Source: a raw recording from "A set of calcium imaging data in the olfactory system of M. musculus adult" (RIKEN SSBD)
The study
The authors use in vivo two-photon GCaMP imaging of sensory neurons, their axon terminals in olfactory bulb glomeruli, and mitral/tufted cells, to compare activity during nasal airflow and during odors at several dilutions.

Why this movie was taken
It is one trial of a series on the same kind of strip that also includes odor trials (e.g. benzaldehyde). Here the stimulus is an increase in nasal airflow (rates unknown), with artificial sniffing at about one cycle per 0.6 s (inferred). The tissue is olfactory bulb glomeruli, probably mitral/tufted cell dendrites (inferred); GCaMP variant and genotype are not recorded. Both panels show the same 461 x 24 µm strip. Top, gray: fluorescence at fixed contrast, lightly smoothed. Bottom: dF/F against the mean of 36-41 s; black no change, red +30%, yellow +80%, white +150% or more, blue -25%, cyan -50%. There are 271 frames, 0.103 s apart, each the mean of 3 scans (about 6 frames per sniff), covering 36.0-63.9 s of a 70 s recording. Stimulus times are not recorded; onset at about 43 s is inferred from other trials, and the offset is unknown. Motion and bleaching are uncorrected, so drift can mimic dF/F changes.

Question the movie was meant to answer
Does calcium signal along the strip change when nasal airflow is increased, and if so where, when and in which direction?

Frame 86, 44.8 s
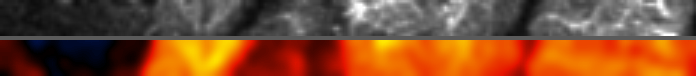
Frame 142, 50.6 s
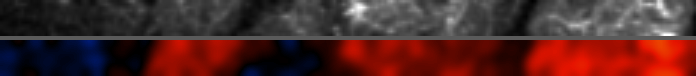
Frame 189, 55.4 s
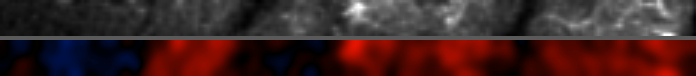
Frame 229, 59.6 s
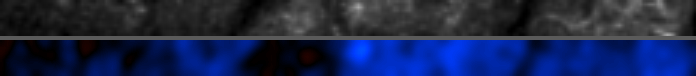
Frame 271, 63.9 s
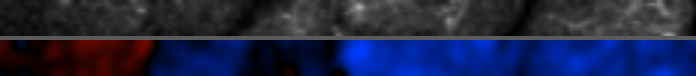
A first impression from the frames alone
Lasting undershoot below rest after the excitation, with weakened sniff input. Seen: after about 56.1 s all three excited patches drop below their resting mean together, reach 12-19% below around 59-60 s and stay low to the end, with sniff swings about half of rest or less. The arched-process patch stays near its mean and the dimmest end rises, so the loss follows earlier excitation. Inference: an after-suppression that lowers both baseline and gain, through adapted sensory neurons, depressed release or lingering inhibition. It could make the nose temporarily less sensitive to ordinary flow. Alternatives: focus shift, since the deepest loss sits on the brightest structures, or patch-specific bleaching.

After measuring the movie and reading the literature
Smell relays go quiet after strong airflow
In one recording, after about 12 seconds of stronger airflow through a mouse's nose, the three most excited patches of its olfactory bulb fell below their resting calcium level and followed each sniff about half as strongly for at least 7 seconds; whether the cause is in the brain, the nose or the air delivery is untested.

What could not be tested comes first. There is no nasal-flow trace, no second airflow trial, no unstimulated trial, no calcium-independent channel and no later test stimulus. The drop is therefore seen; its cause, and any loss of sensitivity to new air or odour, are not.

Resting glomeruli here are not silent. Three patches swing with each artificial sniff by about 7-11% of their mean. Increased airflow roughly doubles their signal, which adapts over 12 s while staying sniff-locked. When the sustained rise ends near 56 s (offset inferred), 3 of 3 excited patches cross below rest within 0.2 s and reach -12, -19 and -17% at 59-60 s in the movie's dF/F. They remain low to the end of the excerpt. Sniff swings fall to 0.49, 0.51 and 0.49 of rest, and to 0.62-0.71 after correction for the lower mean; the arch keeps 0.91. The windows overlap and this is one trial.

Could processing make this? Three-scan averaging and smoothing are constant through the movie and cannot create a late change. The dF/F baseline could bias it, but a 41-43.5 s baseline gives the same result. The excerpt hides the first 36 s and last 6 s, so a long-lived raised baseline before 36 s and full recovery after 64 s cannot be judged. Unsubtracted detector offset and unknown black point make absolute size uncertain. Drift is about 0.2 um, with about a 1% effect, and dark and bright pixels lose equally.

The odour trial gives 1 clear repeat in 3 patches: P3 undershoots with swing 0.30 of rest, while modestly excited P2 keeps 0.94. Sniffing still reached the nose there, so such suppression can be glomerulus-specific. This favours a neural cause.

Several results go against a simple reading. P1, most excited by odour, undershoots late and mildly. Undershoot tracks evoked rise in the airflow trial (r = -0.90) but not in the odour trial (-0.09) or between trials (0.25, wrong sign); resting swing does better with odour (-0.87). P2 drifted down before onset. The near-equal halving in the airflow trial suits weaker air flow after the step, which remains the main rival.

The likely source paper, Iwata et al. 2017, could not be opened. The nearest paper I opened, PMC13066794, reports suppression of odour-excited mitral/tufted glomeruli after odour offset. What may be new is the same pattern after airflow alone, with weaker sniff coupling: a modest new case of a known kind, in one trial.

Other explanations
1. Nasal flow after the step was weaker than before it, or its delivery changed. About 26%. For: no flow trace; near-identical halving of swing in 3 of 3 patches; apparent sniff phase differs after offset in several patches including the arch and odour-trial P2, though this is read against a fixed 1.66 Hz and a 0.01 Hz error would shift it, so it is weak. Against: the arch and dim left keep about 0.9 of their small swings; sniff frequency is unchanged; in the odour trial P2 keeps 0.94 while P3 drops to 0.30. Not excluded in the airflow trial.
2. Slow drift of tone or anaesthesia, an elevated 36-41 s baseline, or lateral inhibition from other glomeruli. About 9%. For: P2 slid before onset; dim left dips during and rises after stimulation in both trials; the first 36 s are not shown. Against: common onset at offset; a 41-43.5 s baseline gives the same result.
3. Focus shift. About 4%. Small drift and 5-7% contrast loss exist; equal fractional loss in dark and bright pixels, the spared arch lying between patches and P3's repeat in a separate trial argue against.
4. Blood-volume absorption. About 2%. It scales mean and swing together; the swing fell more in 3 of 3.
5. Bleaching. About 1%. Sudden onset, partial recovery and P2's return close to rest in the odour trial argue against.

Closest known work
Nearest: PMC13066794 (opened in passages), iScience 2026, awake Thy1-GCaMP6f mice, two-photon imaging of mitral/tufted glomeruli. Odour-excited glomeruli are suppressed after odour ends, glomeruli suppressed during odour can rise afterwards, and the pattern persists. Same: compartment, sign, offset onset, and a region that dips then rises. Different: 5 s odours, not a flow step. Left as possibly new: the same pattern after airflow alone, and the halved sniff-locked swing, which I did not see in the passages read.
PMC4585128 (opened in passages): 30 s odour lowers later mitral/tufted glomerular responses for minutes, mainly through sensory-neuron adaptation. Reduced gain is the same; odour test pulses and no sub-rest baseline in passages read.
PMC8059884 (opened in passages): suppressed mitral/tufted calcium often goes with glutamate below baseline. During odour, not after flow.
PMC8474650 (opened in passages): adaptation added in the bulb, odour pulses.
PMC13116878 (opened in passages): resting glomerular activity is partly airflow-driven. No flow step.
PMC3578271: OFF and inhibited juxtaglomerular cells.
PMC12506969, PMC3027679, PMC7378796: airflow or sniff-locked bulb activity; no post-flow undershoot in passages read.
PMC4219419: odour responses of bulb cell types; nothing on this in passages read.
PMC6596515 (airflow patterns in bulb): not in the open collection, unread.

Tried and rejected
Focus on bright structures: equal fractional loss in dark and bright quartiles; the concentration on bright spots in the colour panel is what an unsubtracted offset would give (inference). Lateral drift: about 1% effect. Bleaching: sudden onset, partial recovery. Baseline choice: 41-43.5 s gives -0.21 to -0.24. 'Undershoot is proportional to excitation': holds within the airflow trial, fails in the odour trial and between trials. Airflow-specific rise of dim left: also occurs with benzaldehyde (+0.16 gray). Sniff-phase shift as firm evidence of altered delivery: too dependent on the assumed frequency. Registration of P1 and dim left during the odour peak failed (false large shifts), so it was not used.

